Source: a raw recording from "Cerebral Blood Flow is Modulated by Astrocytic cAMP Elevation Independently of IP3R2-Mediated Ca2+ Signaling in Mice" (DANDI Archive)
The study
The authors ask whether a rise in cAMP in astrocytes, the cells that wrap brain blood vessels, changes vessel diameter, and whether this needs calcium release through the IP3 receptor type 2 (IP3R2). bPAC, a bacterial enzyme that makes cAMP under blue light, was expressed in mouse cortical astrocytes by AAV.

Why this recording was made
It is one of many, covering IP3R2 knockouts, wild types and other comparisons; it was not chosen for what it shows. Awake female IP3R2 knockout, about 16 weeks, bPAC in astrocytes; somatosensory cortex from above, one-photon macroscope. Albumin-mScarlet labels plasma, so surface vessels are bright; astrocytes, cAMP and calcium are not shown. Left: fluorescence. Right: smoothed change from the first 14 s (grey none, white +5%, black -5%). Bright lines on both walls mean widening, dark lines narrowing; one of each, movement. Slow, even vessel brightening can come from background bleaching. Blue light 14.2-15.2 s; light leak can dim all vessels then. Clip 0-89.4 s, 150 frames, 0.6 s apart, each averaging 3 raw frames; an excerpt of a longer recording. Small sideways shifts corrected; broad brightness changes divided out. Scale not recorded.

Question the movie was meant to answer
Does vessel diameter change after the blue-light pulse in a mouse lacking IP3R2, and if so in which vessels, in which direction and when?

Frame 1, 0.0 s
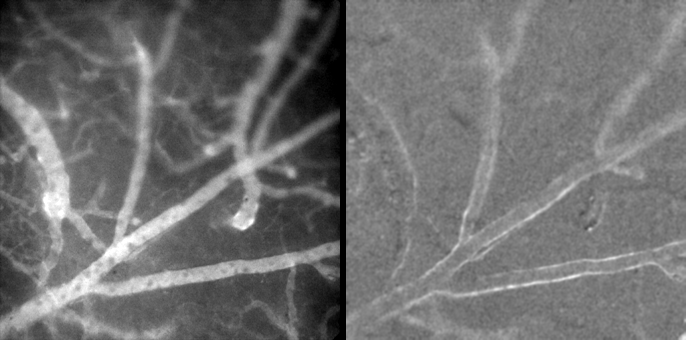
This is the surface circulation of the somatosensory cortex, where pial arteries feed arterioles that dive into the tissue and veins collect the returning blood. Smooth muscle sets arterial diameter. Astrocytes, unseen here, wrap penetrating vessels with endfeet and can release signals that tighten or relax that muscle. In this mouse they lack IP3R2, their main route for releasing stored calcium, so the coming blue light will test whether bPAC-made cAMP can still change vessel diameter.

Labelled plasma fills a long, straight trunk, its lower side branch and a branch running up from it. Their smooth, uniform course and mobile walls suggest arteries, while the broad vessel to the left and the one crossing the trunk and ending in a bright bulb are probably veins. No light has been given, yet the probable arteries are already wider than their own 14 s average. Both walls of the lower branch are bright, as are those at the base of the upward branch, and the trunk shows one strong wall and a fainter partner. With no matching dark edges, movement is a poor explanation. The likely cause is spontaneous vasomotion or arousal in the awake animal, so the baseline is not still, and any later response must exceed this drift.

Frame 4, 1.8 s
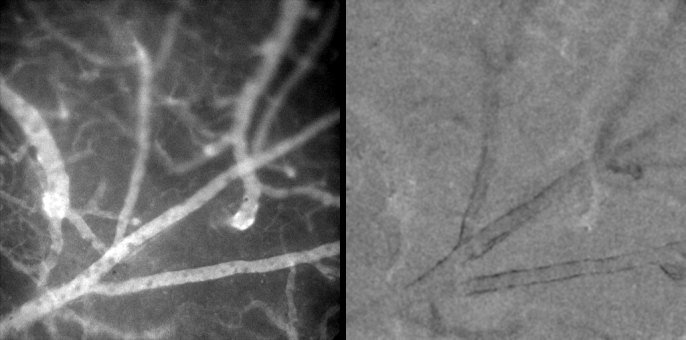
The probable arteries have swung from wider than their baseline average to narrower, still more than 12 s before blue light, so astrocytic bPAC cannot be the cause. They stayed wide through 0.6 s, were losing that width by 1.2 s, and by 1.8 s paired dark edges line the trunk, the lower branch and the base of the upward branch. Narrowing along both walls argues against simple sideways movement. The thinner branch rising beside the crossing vein darkens with them, so it is probably arterial too.

The probable veins do not narrow; the crossing vein and its bulb brighten faintly, without clear paired edges, which could reflect blood volume, focus or the brightness correction. This contrast supports the artery and vein assignments.

The trunk and lower branch go from about 8% above to 4% below their average width in 1.2 s. So large a change probably needs smooth muscle to contract, perhaps under nervous or arousal drive, although a brief fall in the pressure stretching the walls could add to it; neither is measured here.

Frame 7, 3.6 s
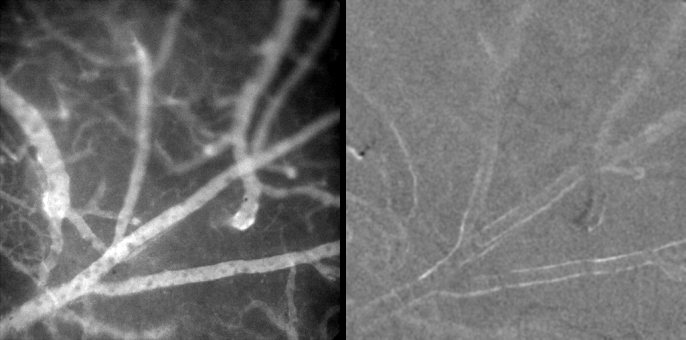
The arteries have swung back from narrow to wide, completing one unprompted cycle more than 10 s before blue light. They stayed constricted at 2.4 s, were close to their average by 3.0 s, and by 3.6 s paired bright edges line the trunk, the lower branch and the base of the upward branch. A short side twig off the trunk switches from dark to bright with them; it ends abruptly and is probably an arteriole diving into cortex. The thin branch beside the crossing vein brightens too, strengthening its arterial assignment.

Such synchrony suggests a shared drive to smooth muscle, or shared pressure. The roughly 3 s wide-to-wide interval falls near the fast end of the 0.1-0.3 Hz diameter rhythm described in mouse pial arteries, which is strong in light sleep and during locomotion (PMC9941497). Heartbeat or breathing made to look slower by sparse sampling could still contribute, but averaging over each frame should weaken them, and a swing of 8-9% is probably too large for them.

The crossing vein's bulb dims from 3.0 s, perhaps as blood volume shifts, but lopsided edges here and on the broad left vein may reflect movement.

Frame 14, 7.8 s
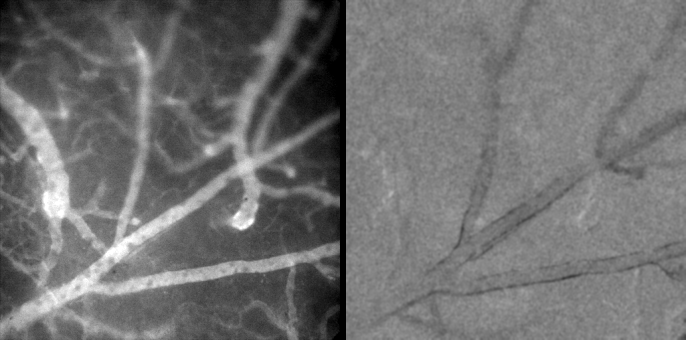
The arteries keep cycling without light: they narrow to about 5% below their average width by 4.8 s, widen to about 5% above it at 6.6 s, and are narrow again by 7.8 s. Narrow phases at 2.4 and 4.8 s and wide phases at 3.6 and 6.6 s put the cycle at roughly 2.5-3 s, though the newest narrowing may not be complete. Swings of this size and smoothness favour rhythmic contraction and relaxation of smooth muscle. Pressure or arousal may set the rhythm, but neither these nor muscle activity is measured.

At 7.8 s paired dark edges line the trunk and lower branch, while the upward branch, the trunk beyond the crossing vein and the short twig darken across their whole width. Probably these blurrier segments also hold a thinner column of plasma.

The crossing vein's lower end brightens at 4.8 s, and weakly at 7.8 s, as arteries narrow. The tissue between vessels brightens a little too, so part of this is shared across the field, perhaps through the brightness correction, and only the remainder could be blood moving into the vein. The pulse must now be judged against whole cycles, not single frames.

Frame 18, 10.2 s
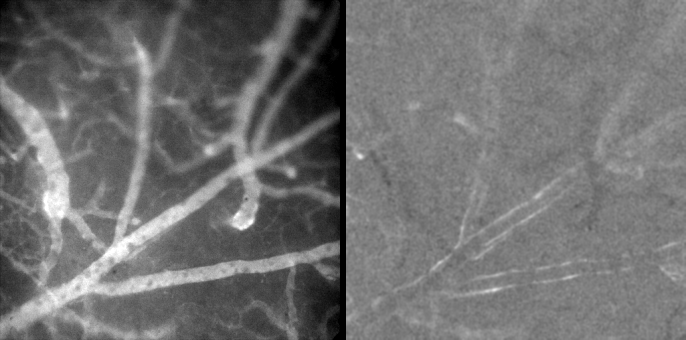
The arteries reach their deepest narrowing of the recording so far at 8.4 s, about 8% below their average width, stay narrow at 9.0 s, and re-widen by 10.2 s, about 4 s before blue light. At 8.4 s the trunk, both branches, the short twig and the branch beside the crossing vein all darken together. By 10.2 s paired bright edges line the trunk and lower branch, and the blurrier segments brighten faintly. At 9.6 s the trunk has one bright and one dark wall, so slight movement mixes into the reversal.

This narrow phase comes 3.6 s after the last, so both the period and the depth of the cycle vary. That is more like vasomotion, with smooth muscle tone drifting under changing arousal, than like a strictly periodic mechanical source.

The crossing vein darkens slightly as the arteries refill. The surrounding tissue dims by less, so the brightness correction explains part of this at most. A bPAC effect would have to outlast or exceed swings this large.

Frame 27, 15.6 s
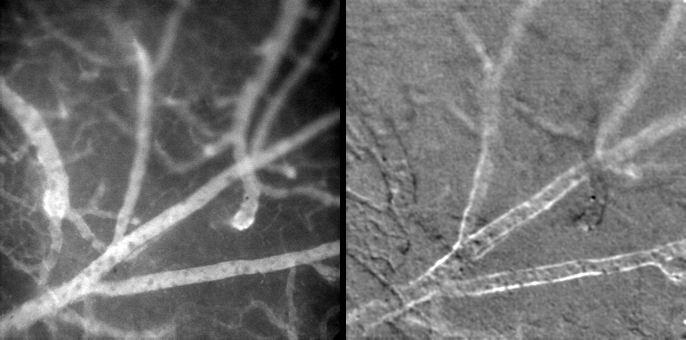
The arteries now widen more than at any earlier moment, and the rise began as the blue light was ending, so this is the first candidate response to the pulse. Another weak cycle preceded it: they were wide until 10.8 s, narrow at 12.0 s and within about 3% of baseline at 13.8 s. At 14.4 s, during the light, the trunk and lower branch are only about 2% wide, with mainly one wall of the lower branch bright. At 15.0 s paired bright edges show a gain of about 7%, and by 15.6 s about 12%, along the trunk, both branches and the end twigs, while the branch beside the crossing vein brightens across its width. Light leak would dim them instead.

From 15.0 s the left vein and its small tributaries show lopsided edges and the brain is slightly displaced, so the animal probably moved as the arteries began to widen.

An onset within about a second is fast for a chain running from bPAC through astrocytic cAMP to relaxed smooth muscle, although bPAC itself raises cAMP rapidly (PMC8522238). Startle or arousal is a strong rival, because even short whisking bouts dilate pial arteries in awake mice (PMC8802326). A direct light effect or a large spontaneous swing also remains possible. Persistence will be the first test.

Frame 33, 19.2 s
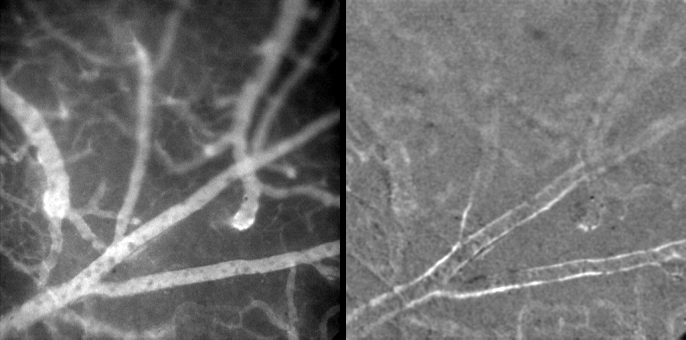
The arteries keep widening for about 3 s, to roughly 21% above baseline in the trunk and lower branch and 16% at the base of the upward branch at 18.0 s. This is about two and a half times the largest excursion before the light, and they skip the narrowing their earlier cycle would predict. Paired bright edges strengthen throughout, with both walls of the upward branch and the outline of the short twig brightening too. Lopsided edges around the left vein fade by then, so movement does not explain the dilation.

By 19.2 s the arteries have lost half of this width quickly. The trunk and lower branch are still about 9% wide and the base of the upward branch about 6%, while the branch beside the crossing vein and the rest of the upward branch are closer to average. This could be a spontaneous narrowing superimposed on a raised diameter, or the response ending.

In size, duration and timing this stands apart from the earlier swings, so a response to the pulse is likely. Relaxed smooth muscle after astrocytic cAMP, without IP3R2, could produce it, but so could arousal or a direct light effect. The veins brighten faintly from 18.6 s, perhaps from increased outflow or bleaching, without clear widening.

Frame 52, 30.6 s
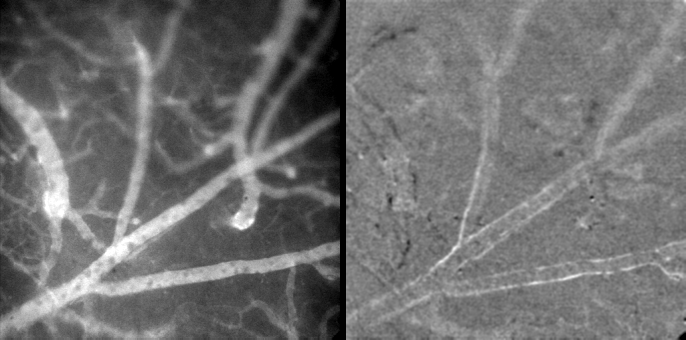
The arteries do not hold the dilation that followed the blue light: by 19.8 s the trunk, lower branch and base of the upward branch are within about 2% of baseline, and they stay near it until 21.0 s. Cycling then resumes, but mostly above baseline. They widen by about 7-9% at 22.2 s and 9-15% at 25.2 s, when paired bright edges line the trunk and both branches and the thin branch beside the crossing vein brightens across its width. The narrow phases between are shallow, near baseline at 27.0 s and about 2% below it at 28.8 s, and by 30.6 s the arteries are moderately wide again.

The large widening at 15.0-19.2 s was therefore transient, which fits a brief relaxation of smooth muscle better than a steady one. The swings afterwards are lifted, however: mean width from 19.8 to 30.0 s is about 3% above the pre-light average, and no narrow phase approaches the 8.4 s depth. A weak, lasting effect of astrocytic cAMP could lift the mean like this, but so could a change in arousal.

The left vein brightens faintly at 22.8 s, then shows patchy dark edges, with no clear widening.

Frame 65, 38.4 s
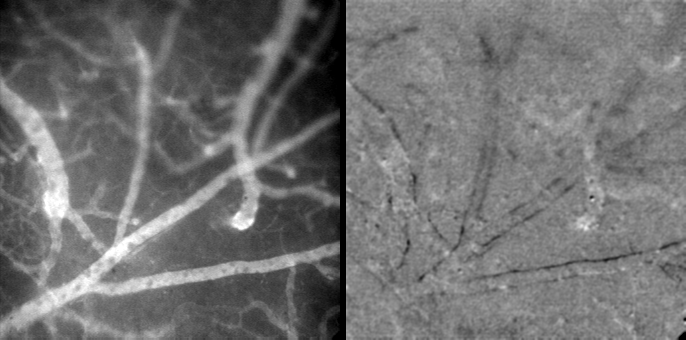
The arteries stay wide from 30.6 to 37.2 s, averaging about 8% above baseline and never less than about 4%, longer than the hold just after the blue light but well below its peak. They then drop to about 6% below baseline by 38.4 s. Paired bright edges on the trunk and lower branch persist throughout, while the branch beside the crossing vein stays bright across its width. Partial dips at 32.4 and 34.8 s, clearest in the upward branch, show the earlier cycle still running on a raised mean.

A delayed, cAMP-driven relaxation of smooth muscle without IP3R2 could raise diameter at this time, as could a period of sustained arousal. The reversal within 1.2 s, however, is probably too abrupt for cAMP clearance alone and suggests a superimposed contraction.

At 38.4 s the trunk shows paired dark edges and the upward branch darkens, but the lower branch darkens mainly along one wall, so movement contributes there. The crossing vein and bulb brighten from 37.8 s, as the arteries lose width. Nearby tissue brightens less, so this may partly be blood from the preceding dilation reaching the vein.

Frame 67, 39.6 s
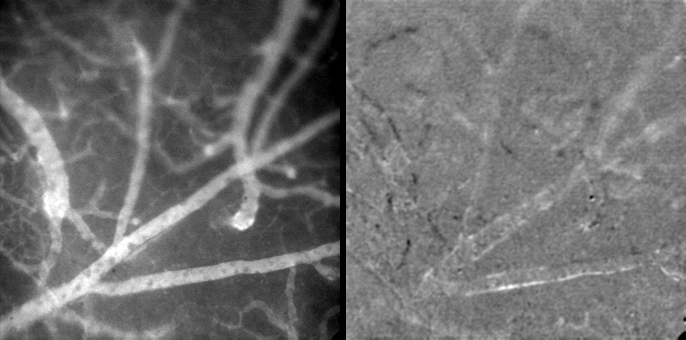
The narrowing at 38.4 s proves brief: the arteries are already losing it at 39.0 s and the trunk and lower branch are about 3-5% wide again by 39.6 s. The trunk brightens across its width, the short twig and the branch beside the crossing vein brighten with it, and the upward branch recovers only to baseline. The lower branch has one strong bright wall and a weaker partner, so slight movement probably adds to real widening.

A dip and recovery within about 2 s is probably too fast for astrocytic cAMP to rise and fall and then act through smooth muscle. It fits better with the rhythmic swings seen before the light, perhaps riding on a raised mean diameter, which would be the more likely place for a slow bPAC effect.

The crossing vein and bulb lose most of their brightening as the arteries refill, and the tissue between vessels dims slightly with them, so part of this opposition is not venous. The left vein's dark edges persist through both arterial states: it has been losing width slowly, about 4% since the start, beginning before the light and without following the arterial cycle.

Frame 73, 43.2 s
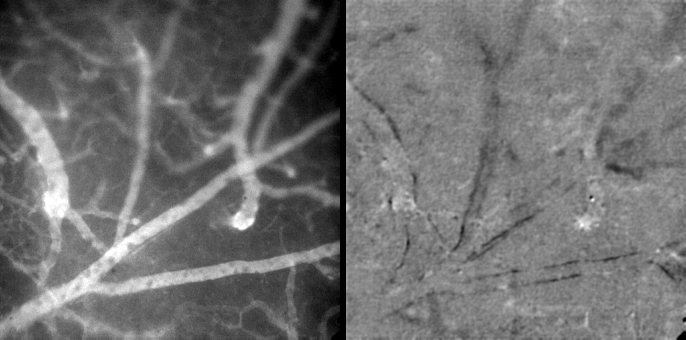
The arteries complete another full swing, widening strongly and then falling below their baseline width within about 4 s. Paired bright edges along the trunk, lower branch and base of the upward branch build to a peak at 41.4 s, when the trunk is about 16% wide, its largest excursion since the post-light dilation. Most of this width is gone by 42.6 s, and dark edges line the lower branch and part of the trunk at 43.2 s.

The fall is nearly simultaneous along the tree: trunk and branches pass their halfway point together at about 42.3-42.5 s. The short twig is perhaps 0.2 s ahead, too little to resolve here. A shared drive to smooth muscle, or shared pressure, explains this better than contraction spreading from small arterioles.

A swing from 16% wide to narrow in under 2 s is probably too fast for astrocytic cAMP alone and favours vasomotion under arousal or pressure, although a bPAC effect on the size or mean of the swings remains possible. The crossing vein and bulb brighten as the arteries lose width, while the left vein darkens mainly along one wall, so movement may contribute there.

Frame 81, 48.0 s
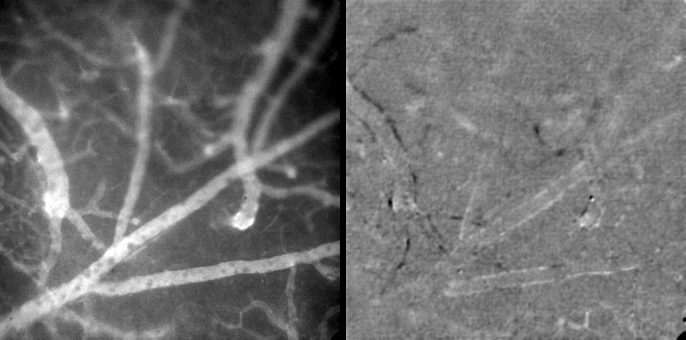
The arteries spend most of this interval below their baseline width, narrowing twice before re-widening. Dark edges on the lower branch and trunk are marked at 43.8 s and largely fade at 45.0 s. By 46.2 s they have returned more strongly, with the trunk and both branches about 8-9% narrow, and the trunk beyond the crossing vein and the branch beside that vein darkening too. The arteries are near baseline by 47.4 s and modestly wide at 48.0 s, when paired bright edges rule out simple sideways movement.

This is the first sustained low period since the light: mean width was about 6% above baseline from 15.0 to 42.6 s and is about 5% below it from 43.2 to 47.4 s. About 30 s after the pulse, any raised diameter has therefore ended. An undershoot after prolonged dilation is possible, as is a change in arousal that tightens smooth muscle. The two narrowings, about 2.5 s apart, show the rhythm continuing on the lowered mean.

At 45.6 s the short twig and trunk darken together, again suggesting a shared drive. The crossing vein's bulb stays bright at 45.0 and 47.4 s, when arteries are near baseline, partly because it has brightened slowly since the start.

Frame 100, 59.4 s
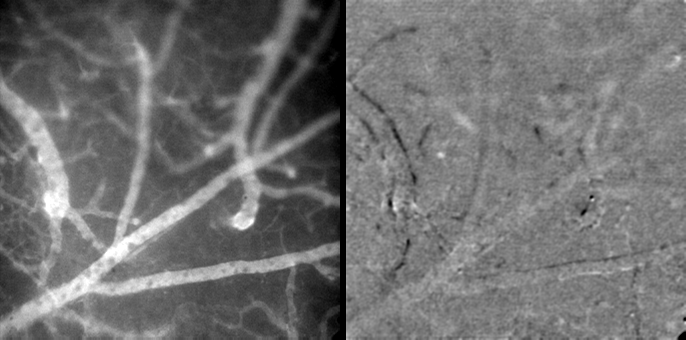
The arteries keep cycling around their baseline width, with smaller swings than before 48 s and one larger dilation. Slightly wide until 49.8 s, they narrow by about 3-6% at 51.0 s, widen by 5-7% at 52.8-53.4 s, when paired bright edges return to the trunk and branches, and narrow again by about 4% at 54.6 s. At 57.6 s strong paired edges line the trunk and lower branch, now about 10% wide, and the upward branch, short twig and branch beside the crossing vein brighten across their width. By 59.4 s that width is gone: the upward branch is slightly dark, and the lower branch has one dark and one bright wall, indicating slight displacement.

Narrow phases about 4 s apart show the same rhythm of smooth muscle, now about a fixed mean. The 57.6 s dilation comes about 42 s after the light, so widespread dilation can arise without a recent pulse, but it reaches only half the size of the one at 18.0 s. Loss within 1.8 s probably reflects vasomotion or arousal more than slow astrocytic cAMP.

The crossing vein's bulb brightens at 54.0 s just as the arteries lose width, which fits blood reaching the vein after an arterial dilation. A dark spot there outlasts the 57.6 s dilation and belongs to a slower local change.

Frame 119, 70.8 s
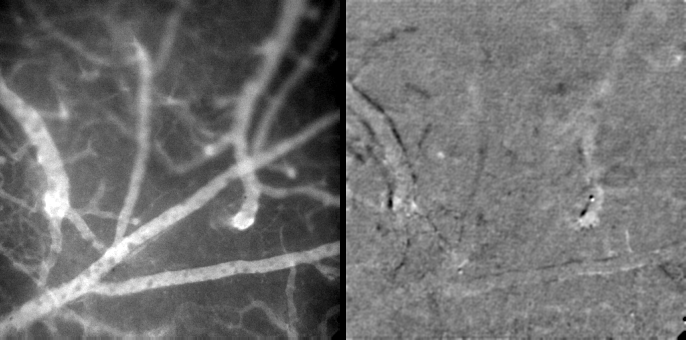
The arteries alternate between narrow and wide phases around their pre-light width, with no net widening about 55 s after the pulse. At 63.0 s paired dark edges line the trunk and both branches, 4-8% narrow, and the branch beside the crossing vein darkens. They pass through slightly wide at 64.8 s to a clear dilation at 66.0 s, when strong paired bright edges line the trunk and lower branch, about 10% wide. They are narrow again at 67.2 s, when the upward branch and short twig darken most, wide by 5-6% at 70.2 s, and near baseline by 70.8 s.

The roughly 4 s cycle resembles the pre-light rhythm, so the same drive to smooth muscle probably persists, without a lasting shift in tone from astrocytic cAMP. The lower branch's opposite-signed walls at 61.2 and 70.8 s indicate movement.

The crossing vein's bulb is brighter at 67.2 s than in the deeper arterial narrowing at 63.0 s, so arterial width alone does not set its brightness. The left vein has dark edges on both walls around a brighter interior and is 6-9% narrower than at the start, most at 61.2 s. Its fine detail is no sharper, so slow narrowing is more likely than a focus change; its slow course, begun before the light, does not point to the pulse.

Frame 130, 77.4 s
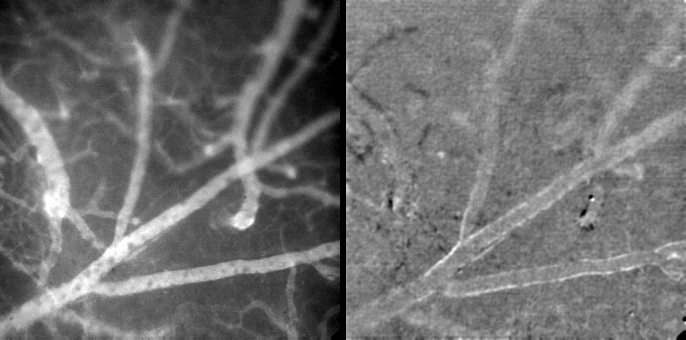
The arteries continue their swings more than a minute after the light, running narrow, wide, narrow and wide again. They are narrowest at 71.4 s, and dark edges still line the lower branch at 72.0 s. The trunk and branches widen by 6-8% at 73.8 s, then narrow by about 5% at 75.0-75.6 s, when paired dark edges also mark the upward branch. After passing near baseline at 76.2 s, they dilate by 6-8% at 77.4 s, with the trunk, short twig and branch beside the crossing vein brightening across their width. That full-width gain favours more plasma over blurred walls alone.

About 4 s separates the narrowings, so the rhythm of smooth muscle continues about an unchanged mean, which argues against a lasting cAMP effect. These late dilations are less than half the size of the 15.0-19.2 s one, so they do not match it.

The crossing vein's bulb is bright at 75.0 s and dimmer at 73.2 and 77.4 s, though nearby tissue shifts slightly in the same sense. The left vein's dark edges are weakening because it is slowly regaining width, from about 7% to 3% below its starting value. This trend is unrelated to the arterial cycle and does not require blood shifting between vessels.

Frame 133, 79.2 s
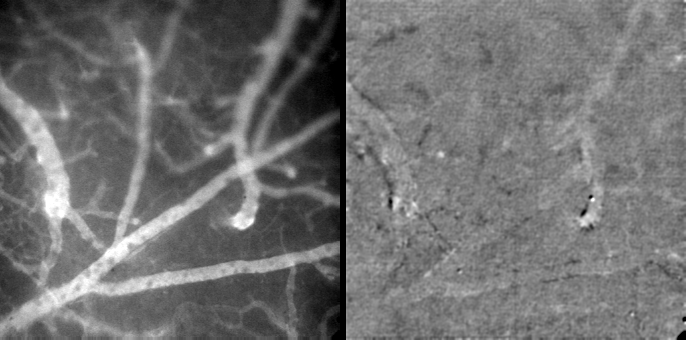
The arteries finish their dilation and give it back quickly: paired bright edges on the trunk and lower branch peak at 78.0 s, about 10-12% wide, weaken by 78.6 s, and almost disappear by 79.2 s, leaving diameters near baseline. This full loss within 1.2 s, about 64 s after the light, fits rhythmic vasomotion under pressure or arousal better than slow clearance of astrocytic cAMP. Trunk and branches lose their width together, reaching half at about 78.6 s; the short twig is at most about 0.15 s earlier, too little to show that smooth muscle tightens first in small arterioles.

As the arteries narrow, the crossing vein brightens along its length, tributary included, and remains bright at 79.2 s. Tissue beside it hardly changes from baseline, so the brightness correction alone explains this poorly. It comes about 1.2 s after the arterial peak, as if blood from the dilation had reached the vein; other work in awake mice finds slow vascular rhythms passing from arteries to veins with a delay of about 0.3 s, with wide spread (PMC12361817). Focus or slow background bleaching could contribute, and no paired edges show venous widening. The left vein's dark edge remains mainly on one wall although its width has nearly recovered, suggesting slight displacement.

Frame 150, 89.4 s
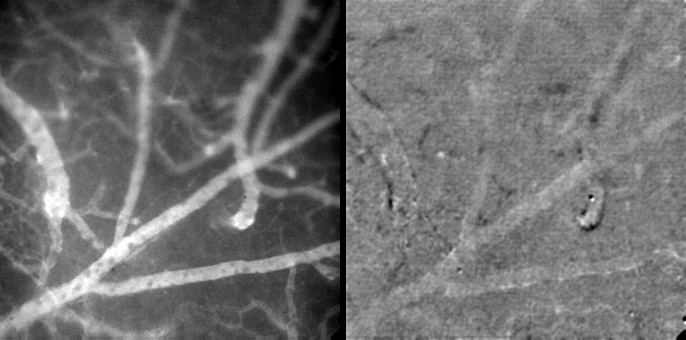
The arteries end the excerpt still cycling: they are slightly wide at 81.0 s, narrow by 7-8% at 82.2 s, near baseline at 84.0 s and narrow by about 9% at 85.8-86.4 s, when paired dark edges line the trunk and both branches. They refill by 87.6 s. About 4 s separates the narrowings, so the same rhythmic drive to smooth muscle probably continues about 70 s after the pulse. At 87.6-89.4 s the trunk brightens across its width with few sharp edges and stays within about 4% of baseline, so slow bleaching of the background may add to it.

The crossing vein's bulb has a bright interior and a dark outer rim by 89.4 s, and this end of the vein is about 7% narrower than at the start. Its detail has softened, so a focus change may contribute. The left vein is back near its starting width.

Without IP3R2, the arteries did widen together just after the light, for about 4 s and by up to 21%, more than any other swing in the excerpt. That makes a response to the pulse likely, but astrocytic cAMP, startle and a direct light effect cannot be separated here. No artery shows a lasting change; a small or slow effect would need averaged trials and controls without bPAC.

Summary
Pial arteries feed this cortex, and their diameter reflects smooth muscle tone and blood pressure. Astrocytes around vessels may influence that tone; here, lacking IP3R2, they were given a light-driven cAMP pulse. Before it, the arteries already swung together between about 8% wide and 8% narrow every 2.5-4 s, narrowing most at 8.4 s. As the light (14.2-15.2 s) ended they widened, by about 7% at 15.0 s and 21% at 18.0 s, and were back near baseline at 19.8 s. Swings then ran mostly above baseline, with wide phases at 22.2 and 25.2 s, a continuous one at 30.6-37.2 s (about 8%) and another at 41.4 s (16%), broken by a brief narrowing at 38.4 s. They fell below baseline at 43.2-47.4 s, then cycled around it every 4 s or so to the end, with dilations of about 10% at 57.6, 66.0 and 78.0 s. The veins did not widen; the left vein narrowed slowly by about 8% until 61 s and recovered, a drift that began before the light.

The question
Yes for the change, not for its cause. The trunk, both branches and the probable arteriole beside the crossing vein widen together from 15.0 to 19.2 s, peaking at 18.0 s at two and a half times the largest excursion before the light; no later swing equals it. Mean width stays about 6% raised until 42.6 s, dips, and then returns to baseline. Arteries also widen at 15.0-18.0 s in another recording from this mouse and in two other knockout mice, though a further knockout recording shows narrowing, so a light-timed dilation without IP3R2 is likely. In the second recording from this mouse, however, width is not raised at 30-37 s and a dilation of about 16% occurs near 39 s, so the later wide phases here cannot be assigned to cAMP. The onset within about a second, with slight brain movement, also fits startle: even short whisking dilates pial arteries in awake mice (PMC8802326). Recordings without bPAC would be needed to separate these.

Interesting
1. The arteries cycle in near synchrony every 2.5-4 s, before and after the light, settling near 0.25 Hz. This lies within the 0.1-0.3 Hz rhythm of mouse pial arteries, which is strong in light sleep and locomotion (PMC9941497), so the animal's state may matter. I am confident of the swings and fairly confident that smooth muscle drives them, because they are large; slow sampling of heartbeat or breathing is less likely. Faster imaging with ECG, breathing and pupil recording would test it.

2. The crossing vein's lower end and bulb brighten as arteries lose width (37.8 s, 79.2 s). Part of this is shared by the tissue between vessels, so the brightness correction contributes. The rest follows arterial widening by about 1.2 s, as if blood from each dilation then reached the vein. Confidence is low to moderate, because focus may contribute. Two-photon diameter and flow measurements in both vessels would test it.

3. Small dark spots on the trunk and lower branch keep their pattern from 0.0 to 89.4 s. Flowing blood cells should blur or move, so these may be cells on or in the vessel wall, perhaps perivascular macrophages shading the plasma. This is a guess; macrophage and smooth muscle labelling in the same field would test it.

